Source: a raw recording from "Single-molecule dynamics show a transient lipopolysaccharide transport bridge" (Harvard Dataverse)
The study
The authors film single dye-labelled subunits (LptA to LptE) of the machine that carries lipopolysaccharide from inner to outer membrane in bacteria (inferred to be live Escherichia coli), to study how they move and how long spots last.

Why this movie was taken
It is one of many recordings in an arabinose series (labels 0, 1, 5, 15, 30; concentrations unknown) inducing LptC(G153R), a mutant with disrupted binding to LptA; this one is label 15. Yellow to white: labelled LptC, the inner-membrane-anchored subunit (tag and dye unknown), in TIRF, which lights only the cell side next to the coverslip. Blue: cell bodies from one inverted phase-contrast still taken about 26 s earlier and repeated in every frame, so it cannot show change and may be offset. 150 frames, 0.10 s apart, 0 to 15.2 s, the start of a 51 s recording; no stimulus recorded. Crop 30.7 µm wide, 0.080 µm per pixel, smoothed, static background subtracted, fixed contrast (brightest objects saturate), no bleach or drift correction. Spots may vanish by bleaching, blinking or leaving the lit zone; some may be dye on the glass. Brightness and counts are not comparable between movies.

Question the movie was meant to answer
How do individual labelled LptC spots behave over time, moving or staying in place, when the mutant LptC is induced at this dose?

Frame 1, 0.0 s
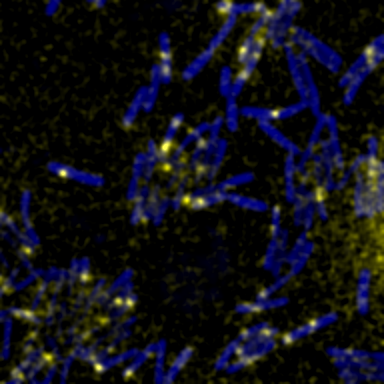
The rod-shaped cells, presumably *E. coli*, must carry lipopolysaccharide from the inner membrane, where it is made, across the watery periplasm to the cell surface. From other work, the ATP-driven LptB2FG complex extracts it from the inner membrane and passes it to LptC, which is anchored by a single transmembrane helix. LptC hands it to LptA, whose β-jellyroll domains form a bridge to LptD and LptE in the outer membrane.

Mobility can therefore report assembly: LptC free of a bridge should diffuse in the fluid inner membrane, whereas LptC joined to the nearly immobile outer-membrane partners should stay put. The G153R mutant binds LptA poorly, so once induced it may compete for LptB2FG and leave fewer complete bridges. Whether the label sits on mutant or normal LptC is not stated.

At this moment, labelled LptC appears as sparse, compact spots, often one or a few per cell, in isolated rods and crowded clusters alike, while many cells show almost none. Some cells also carry fainter, spread signal, possibly moving or out-of-focus molecules. The compact spots would suit slow or tethered LptC, but a single frame cannot establish that. The diffuse patch outside cells near the right-hand cluster is probably not membrane-bound LptC.

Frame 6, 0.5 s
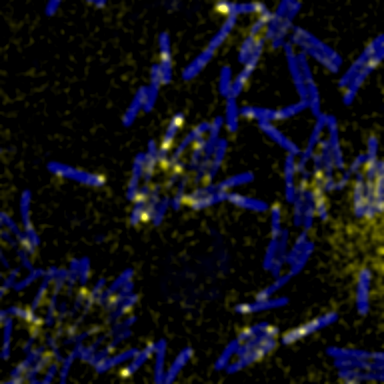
LptC appears to be in at least two mobility states, with some molecules roaming the inner membrane and others held for several frames. In the rod beside the lower-right cluster, the signal redistributes along the long axis almost every 0.1 s, from separate spots to a smear, then to one end, then to the middle. This is what freely diffusing, single-helix LptC would do, since inner-membrane proteins of this kind typically cover a few tenths of a micrometre per 0.1 s.

Other spots hold their place, including one at a cell pole near the top edge and one in the central cluster that lasts from about 0.2 s to the end. They could be LptC in a bridge, but half a second is too short to exclude slow complexes, polar confinement or dye on the glass.

In the isolated rod, LptC near one end fades as another spot appears at the far pole. Both are visible at 0.2 s, about 3 µm apart, so this is probably two molecules rather than one crossing the cell.

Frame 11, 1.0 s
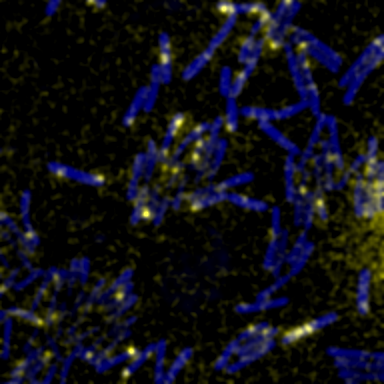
The two mobility states persist, and LptC held in place now shows different fates. In the isolated rod, spots near both ends stay put together from 0.6 to 1.0 s, which confirms at least two molecules rather than one crossing. The held spot in the central cluster has now lasted about 0.8 s. A roaming single-helix protein would usually have left that position, so a bridge or another slow complex is more plausible, though dye on the glass still fits.

In the short rod left of the mobile cell, LptC sits at one pole until 0.7 s and is gone by 0.8 s. That abrupt loss fits bleaching or blinking, but also release followed by rapid diffusion, so its lifetime is not yet a bridge lifetime. LptC at the pole near the top edge dims and spreads along the cell end, so tethering there looks less certain than before.

The mobile cell keeps reshuffling its signal, gathering toward one end by 0.8 s and then shifting back toward mid-cell, as expected for several unanchored molecules.

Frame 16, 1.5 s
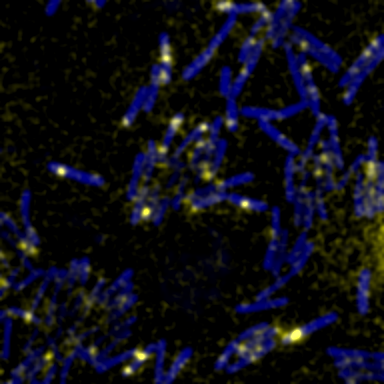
LptC appears to change from roaming to confined within single cells. In the mobile cell, the LptC stretched along much of one half at 1.0 s gathers by 1.2 to 1.3 s into one intense spot about a third of the way along the rod, then barely shifts through 1.5 s. Free single-helix LptC should have spread again, so capture into a slower complex, perhaps a bridge, is plausible. Several molecules meeting briefly would look similar, and saturation hides their number.

In a rod beside the central cluster, LptC is blurred at 1.2 to 1.3 s and sharp at 1.4 to 1.5 s, as expected if a molecule slows or a new one arrives. The held spot in the cluster persists, now for about 1.3 s, but it has crept steadily by about 0.5 µm since 0.2 s. That makes dye on the glass and a fixed bridge less likely, and a slow complex more so.

In the isolated rod, LptC at one end fades after 1.2 s while the other end keeps its spot, so loss is molecule-specific. LptC returns to one pole of the short rod from 1.1 to 1.4 s and is gone at 1.5 s. The return suits blinking or a mobile molecule revisiting, though a second molecule is possible.

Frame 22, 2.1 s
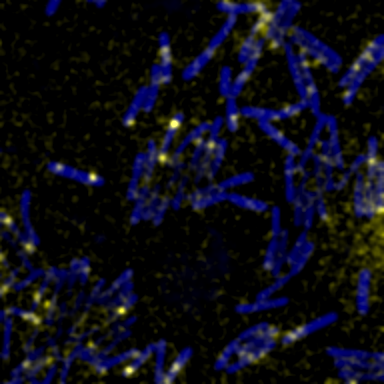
LptC's confinement proves reversible. In the mobile cell, the gathered LptC stretches along the rod at 1.6 s, separates into two spots at 1.7 s, spreads further by 1.9 s and is faint at 2.1 s. The capture into a slower complex I suggested earlier now looks less likely than several mobile molecules meeting briefly, although release from a short-lived complex still fits. The final dimming could be bleaching or movement out of the lit zone.

The rod beside the central cluster shows the same reversal, as its sharp LptC spot weakens and blurs from 1.6 s, consistent with renewed diffusion.

Other LptC stays put. At a cell end on the cluster's upper edge, a spot sharpens by 1.7 s and holds through 2.1 s, probably in a slow complex or confined by the pole. The creeping spot I had followed at the cluster's opposite edge since 0.2 s drops out abruptly by 1.6 s after about 1.4 s. Bleaching or blinking would do this, and so would release followed by fast escape, so its dwell gives no bridge lifetime.

In the isolated rod, LptC returns at the end that had gone dark, about 0.4 µm further inward, while the other end fades; both spots coexist meanwhile, so no single molecule need have crossed.

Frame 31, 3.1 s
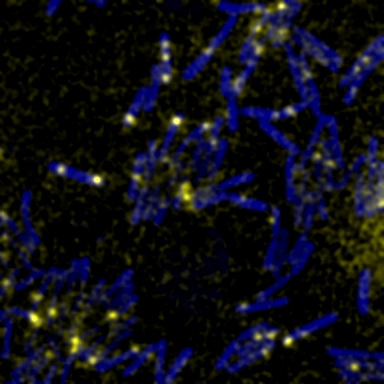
LptC mobility now looks graded rather than two-state. At the edge of the lower-left cluster, a compact LptC spot stays put until about 2.4 s, then creeps roughly 0.8 µm by 3.1 s without smearing. That is too mobile for a fixed bridge and slower than the roaming molecules. It may be LptC in an unbridged LptB2FG complex or one moving intermittently, although one molecule replacing another would look similar.

LptC at the cell end on the central cluster's upper edge stays sharp for the whole interval, shifting only about 0.3 µm toward the pole, so tethering or confinement there remains plausible. In the isolated rod, LptC near one end dims around 2.4 s and recovers while the other end keeps its spot.

The mobile cell's LptC is spread at 2.9 s but concentrated at one pole at 3.1 s, which again favours brief crowding over capture. The patch flaring inside the central cluster at 3.1 s has lasted one frame, too short to classify.

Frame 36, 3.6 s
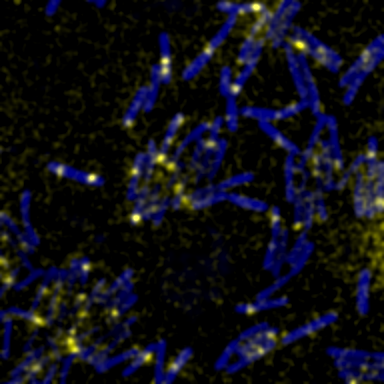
LptC held in place can be lost within one frame. At the cell end on the central cluster's upper edge, LptC stays compact through 3.5 s, then leaves only faint signal along the rod at 3.6 s. After roughly 1.8 s in place, release from a bridge or slow complex would fit, but so would bleaching that unmasks other molecules. LptC also appears at another pole of the same cluster at 3.4 s and holds for three frames, too briefly to call tethered.

The flaring patch resolves into at least two LptC spots by 3.3 s. One barely moves while the other creeps about 0.5 µm before both weaken at 3.6 s, so several molecules contributed and they differ in mobility.

In the isolated rod, the brighter LptC spot creeps about 0.4 µm inward while its partner stays put, supporting graded mobility, probably including LptC in slow, unbridged complexes. In the mobile cell, polar LptC dims from 3.2 s, brightens at 3.5 s and is gone at 3.6 s, as expected for repeated brief visits, although blinking could contribute.

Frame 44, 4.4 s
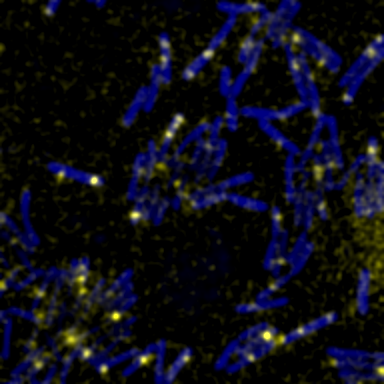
LptC now repeatedly disappears and reappears at nearly the same places, so losing a spot for a frame or two cannot be read as release. At the outer pole of the central cluster, LptC fades from 3.8 s, is almost gone at 3.9 to 4.0 s and is back from 4.1 s. A spot in the lower-left cluster drops out at 4.1 s and returns within about 0.3 µm. Dye blinking on a held molecule fits both, though a mobile molecule could revisit a pole or a binding site.

The weakening I reported at 3.6 s in the central patch was temporary: LptC there is bright again at 3.7 to 4.0 s, nearly stationary, and mostly gone by 4.3 s.

Among the crowded cells to the right, two LptC spots about 1.1 µm apart at 3.9 s fuse into one bright spot by 4.1 s and separate again by 4.4 s. The brighter one creeps about 0.7 µm meanwhile. Two slow molecules passing close together explain this better than one slow complex, and show that a bright, compact spot need not be a single LptC. The isolated rod still keeps LptC near both ends, with shifts of only about 0.3 µm, which favours slow or confined molecules.

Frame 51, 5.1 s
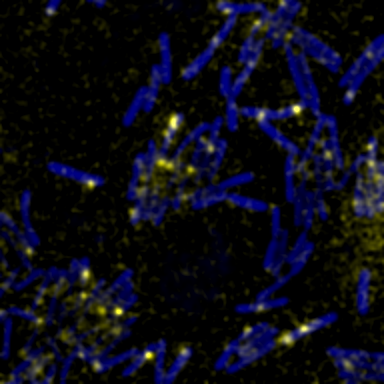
LptC at the edge of the lower-left cluster has the longest dwell of this interval. It remains from 4.4 to 5.1 s, even as a second spot appears about 0.8 µm away at 4.6 s, but creeps about 0.5 µm on the way. A slow complex is therefore likelier than a fixed bridge, which I cannot exclude, and dye on the glass is unlikely. At the outer pole of the central cluster, LptC holds until 5.0 s and is dim at 5.1 s. The isolated rod loses LptC from one end by about 4.8 s and its brighter spot weakens at 5.1 s; blinking means neither need be release.

Roaming LptC also localises again. In the branched rods above, spread signal at 4.7 s becomes two spots that stay put from 4.9 to 5.1 s, too briefly to call capture.

In the lower-right cluster, a bright spot dims sharply at 4.7 s just as LptC brightens at the mobile cell's adjoining pole. Membrane-anchored LptC should not cross between separate cells, so these are probably different molecules. The mobile cell then spreads its LptC along the rod, as before.

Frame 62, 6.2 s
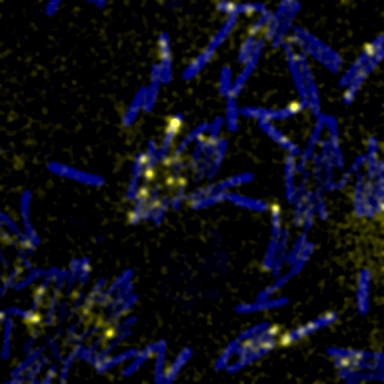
LptC that looked fixed now often turns out to creep, so much of the held population may sit in slow complexes rather than locked bridges. At the edge of the lower-left cluster, one spot flickers, drifts roughly 0.6 µm and is lost by about 6.0 s. This makes the bridge I allowed at 5.1 s, and dye on the glass, less likely. A neighbouring spot persists from 5.3 to 6.2 s while moving about 0.5 µm. Unbridged LptB2FG–LptC could behave this way, but brief, repeated binding would too.

The isolated rod loses its last bright LptC by 5.3 s and stays dark for 0.9 s. That is longer than the brief losses earlier, so bleaching or departure from the lit zone is more likely than a short blink. The upper-left rod, by contrast, gains mobile LptC from 5.3 s, probably from its unlit side.

In the mobile cell, LptC stays at one pole from 5.8 s while other signal reaches the far pole, confirming several molecules.

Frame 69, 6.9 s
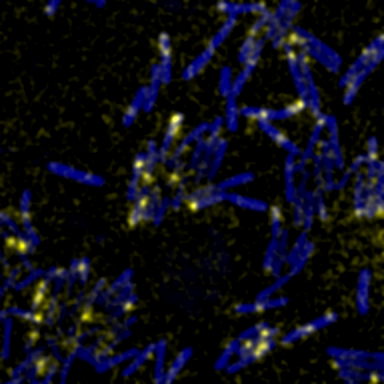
LptC at the cell end on the central cluster's upper edge turns out to be more than one molecule. The intense spot at 6.2 s separates into two neighbours about 0.9 µm apart by 6.5 s, then merges into a streak by 6.9 s, without leaving that part of the cell. This favours confinement by the pole or slow complexes over one fixed bridge, so some of the long dwells I noted there may have pooled several molecules.

Inside the cluster, LptC holds position from 6.2 to 6.5 s, then appears about 0.8 µm away by 6.7 s and holds again, while its neighbour barely shifts, arguing against whole-field drift. Brief release and rebinding would look like this, but so would one molecule darkening as another appears.

Other holds loosen. In the mobile cell, LptC leaves the pole from 6.4 s, spreads along the rod and dims. In the branched rods, a spot stationary until 6.7 s stretches and weakens. Both suit a return to diffusion, though bleaching may contribute. The isolated rod stays almost dark.

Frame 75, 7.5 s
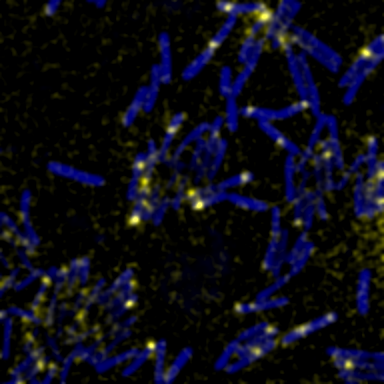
LptC still exchanges between local gatherings and wider spread in several rods, while a few molecules barely move. At the right edge of the lower-left cluster, one spot stays within about 0.2 to 0.3 µm through all seven frames. It is the best candidate here for a bridge, although 0.6 s also fits a slow complex or dye on the glass. Deeper in that cluster, LptC streaks along a rod, breaks up at 7.1 s, returns at 7.3 s and is left mainly at one end, as expected for roaming molecules.

In the upper-left rod, the mobile LptC I described earlier is split at 6.9 s between the pole and a site about 1.3 µm away. It gathers at 7.0 to 7.2 s into one bright spot about 1 µm from the pole, then fades by 7.5 s, as a brief meeting of mobile molecules would. A different pole, on a rod branching from the central cluster, keeps LptC from 7.2 to 7.5 s. Polar geometry may slow escape without LptA binding.

The isolated rod has stayed almost dark for over 2 s, making bleaching or lasting departure from the lit zone likelier than a short blink.

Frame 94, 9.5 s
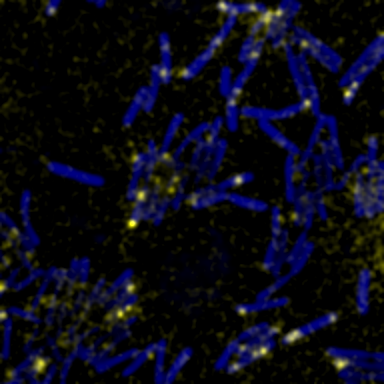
LptC can stay near one site for seconds even while other molecules keep redistributing. At the central-cluster pole facing the lower-left cluster, a compact LptC spot stays within roughly 0.4 to 0.5 µm over 2 s. It dims at 7.9 to 8.0 s, recovers by about 8.3 s and then stays bright to 9.4 s. Blinking of a slow or confined molecule fits, as does replacement by another at the pole.

At the right edge of the lower-left cluster, the bridge candidate keeps its place through 8.6 s, dims at 8.9 s and is back there by 9.0 to 9.2 s. A second spot persists from 8.6 s but wanders, between about 0.7 and 1.2 µm inward. Blinking of a held molecule fits the candidate, but so does replacement by another, so it remains unproven, while its neighbour is too mobile for a fixed bridge.

The short rod also keeps LptC at one pole despite flicker. In the mobile cell, signal shifts between spread and mostly one end, continuing its diffusion-like exchange, while the isolated rod stays almost dark.

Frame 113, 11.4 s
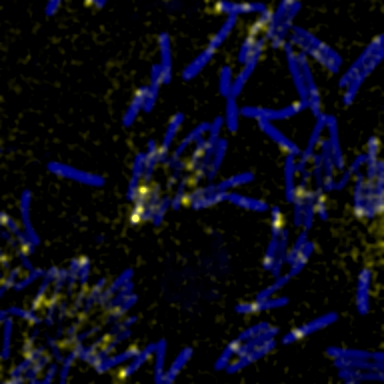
LptC at the best bridge candidate is lost, so that site's dwell is bounded but its cause is still open. At the right edge of the lower-left cluster, the candidate holds within roughly 0.5 µm despite changing brightness and is last seen at 10.6 s. After nearly 4 s of interrupted dwell, release from a bridge would fit, but so would bleaching. Its neighbour outlasts it, creeping about 0.7 µm further inward between 10.4 and 10.8 s and flickering weakly afterwards. The two are therefore separate molecules that differ in mobility, and a field-wide focus change is unlikely.

At the central-cluster pole facing it, LptC dims and blurs at 10.1 to 10.4 s, rebrightens at 10.5 s and resolves into two spots about 0.75 µm apart by 11.4 s. The seconds-long stay I reported there may therefore have pooled several visiting molecules.

In the right-hand chain, LptC appears near one cell end at 10.7 to 10.8 s and moves only about 0.4 µm by 11.4 s. The mobile cell almost empties at 10.3 to 10.4 s, then regains LptC, consistent with diffusion through the lit zone.

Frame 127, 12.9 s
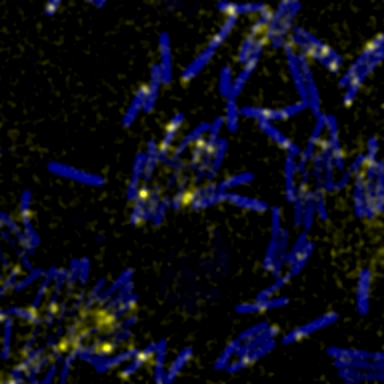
LptC again leaves sites while others stay occupied, and the stays still look more like slow or confined molecules than fixed bridges. At the central-cluster pole facing the lower-left cluster, the two resolved LptC spots persist to 11.7 s and almost vanish by 11.9 s, after which one weaker spot flickers there, brightest at 12.4 s. Their neighbour, about 2 µm away, holds through 12.1 s, so a focus change is unlikely; bleaching or escape from the pole both fit. That neighbour then fades and by 12.9 s is bright again within about 0.4 µm, suiting blinking of a held molecule or reoccupation of the site.

In the right-hand chain, the LptC I followed near the cell end creeps roughly 0.8 µm away from that end by 12.1 s and fades, which weakens a bridge there. A second spot appears nearer the end from 11.8 s, brightens by 12.3 s and dims by 12.5 s, so the site holds more than one molecule.

At the edge of the lower-left cluster, LptC arrives at 11.7 s beside the vacated candidate site, about 1 s after that site emptied, creeps about 0.7 µm and dims by 12.9 s. A new molecule or a long dye dark state would both fit. Deeper inside, blurred signal grows, probably several mobile or out-of-focus molecules.

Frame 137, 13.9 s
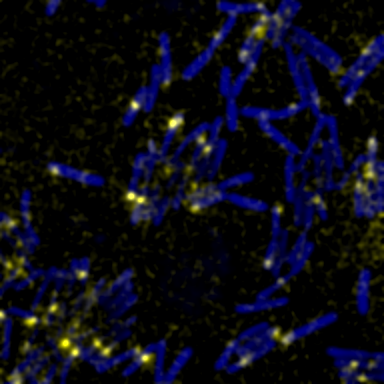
LptC is still exchanging between brief local gatherings and diffusion, and the isolated rod now shows that a long dark period need not mean bleaching. After staying almost dark since 5.3 s, that rod regains LptC at one end by 13.6 s and keeps it there through 13.9 s. A mobile molecule entering from the unlit side is likeliest, though a long dye dark state would also fit, so my leaning toward bleaching for that cell is weakened but not excluded for the original molecules.

Inside the lower-left cluster, blurred LptC gathers into one intense spot at 13.1 s, stretches at 13.2 s, shifts by 13.4 s and is gone by 13.6 s. Such a short life suits passing crowding or a focus excursion more than bridge assembly.

On the central cluster's lower edge, one LptC spot lasts to 13.4 s, then gives way to spread signal, as release or bleaching among mobile molecules would. Near the neighbouring cell end, LptC flickers, shifts about 0.5 µm and gains a partner from 13.4 s, again favouring confined or slow molecules.

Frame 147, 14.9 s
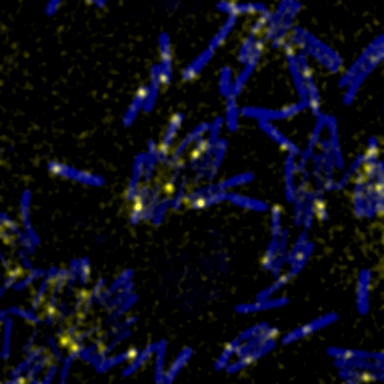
LptC splits again into molecules that stay for a second and molecules that disperse, even between neighbouring cells. In the lower-left cluster, two spots about 1 µm apart keep their places within roughly 0.3 to 0.4 µm from 13.9 to 14.9 s despite flicker. A second pair nearby holds only to 14.2 s and breaks up by 14.6 s. The lasting pair would suit bridged LptC, but slow complexes still fit.

At the cell end about 2 µm from the central-cluster pole, two LptC spots merge by 14.2 s and creep together about 0.5 µm. The merged spot dims at 14.6 s, is back at the same place by 14.7 s and is bright at 14.9 s. Blinking of slow or confined molecules explains this better than loss and replacement. The mobile cell's polar LptC likewise fades by 14.6 s, and signal is at mid-cell by 14.9 s.

The isolated rod keeps LptC at its end apart from a brief dip at 14.2 s, now for about 1.4 s, so the newcomer seems slowed or confined there. Weaker LptC also flickers in the other half from about 13.9 to 14.5 s, so more than one labelled molecule has probably returned. The persistence of the bright spot, with that of the lower-left pair, argues against a field-wide focus loss at 14.6 s.

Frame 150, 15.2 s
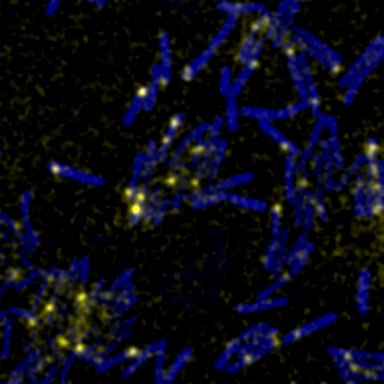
LptC ends the movie as it began, in a mix of roaming and slow molecules, and even the steadier sites prove composite or mobile. At the cell end near the central-cluster pole, the bright LptC spot stays close to its place while two others brighten about 1 µm apart, giving three spots by 15.1 to 15.2 s. Several molecules therefore share that cell end or its tightly packed neighbours.

The lower-left pair I thought would suit bridges is less uniform. One LptC spot stays within about 0.2 µm, while its partner shifts about 0.4 µm outward, more like a slow complex or molecular exchange.

LptC at the base of the branched rods vanishes between 14.9 and 15.0 s, which bleaching, blinking or escape could explain. The mobile cell spreads its LptC along the rod again.

The isolated rod holds LptC at its end, now for about 1.7 s. No site proves a bridge, and this dose alone cannot show what G153R changes.

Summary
Lipopolysaccharide is made at the inner membrane. From other work, LptB2FG extracts it and passes it to membrane-anchored LptC, which hands it to the LptA bridge leading to LptD and LptE in the outer membrane. LptC outside a bridge should diffuse, whereas bridged LptC should stay almost still.

Here labelled LptC showed both roaming and slow behaviour. In the mobile cell, LptC spread, gathered and dispersed repeatedly: one bright focus at 1.2 to 1.5 s had spread by 1.9 s. Elsewhere spots stayed compact for about 1 to 4 s, but most crept 0.4 to 1 µm, flickered, or proved to be several molecules, as at the central-cluster pole at 11.4 s and the neighbouring cell end at 15.2 s. The best bridge candidate, at the edge of the lower-left cluster, lasted from about 6.8 to 10.6 s with interruptions; its neighbour crept away, and new LptC reached the vacated site at 11.7 s. The isolated rod was almost dark from about 5.2 s, then regained LptC by 13.6 s. Signal in the cells fell by roughly a quarter, as bleaching would cause, with no obvious overall shift towards roaming or staying.

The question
The movie answers this partly. At this dose, individual cells clearly contain LptC that moves and LptC that stays near one place. Roaming is clearest in the mobile cell from 0 to 2.1 s; staying is clearest in the lower-left candidate and in the isolated rod from 13.6 to 15.2 s. Staying rarely meant fixed. Of the stays lasting at least 0.8 s, only about 2% kept within 0.12 µm over a 0.8 s window, against 33 to 40% in two uninduced recordings of the series. Simultaneous spots did not move together, so whole-field movement does not explain this. Other induced recordings also shifted more than the uninduced ones, although two at the same dose label still had 16 to 18% fixed.

That difference is what fewer complete bridges would produce, but so few recordings, crowding and possible differences in cells or preparation leave it suggestive. The movie does not give bridge lifetimes, because bleaching, blinking, crowding and departure from the lit zone also end or interrupt spots. It cannot by itself show what G153R changes, and whether the label marks mutant or normal LptC is not stated.

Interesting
First, most LptC that seems held actually creeps, as at 0.2 to 1.5 s in the central cluster and 2.4 to 3.1 s in the lower-left one. It could be unbridged LptB2FG–LptC, or LptC that binds briefly and repeatedly. I am fairly sure of the creeping and have low to moderate confidence in either cause, because one molecule replacing another can look similar. Tracking many cells across the dose series, with two-colour imaging of LptB, could separate these.

Second, LptC often dwells at or near cell poles, including the isolated rod's end from 13.6 s and the central-cluster pole. Polar geometry may slow its escape, or slow complexes may collect there. I am moderately sure of the dwells but unsure of any enrichment, since projection at a curved end also concentrates signal. Comparing polar occupancy with an unrelated single-helix membrane protein would test this.

Third, the isolated rod regained LptC after about 8 s of near darkness, with a weaker second signal from about 13.9 to 14.5 s. Labelled molecules probably entered from the unlit side, perhaps after slow exchange around the cell, but long dye dark states are possible. I am sure of the return but not its cause. Whole-cell illumination, with fixed cells as a blinking control, would distinguish them.

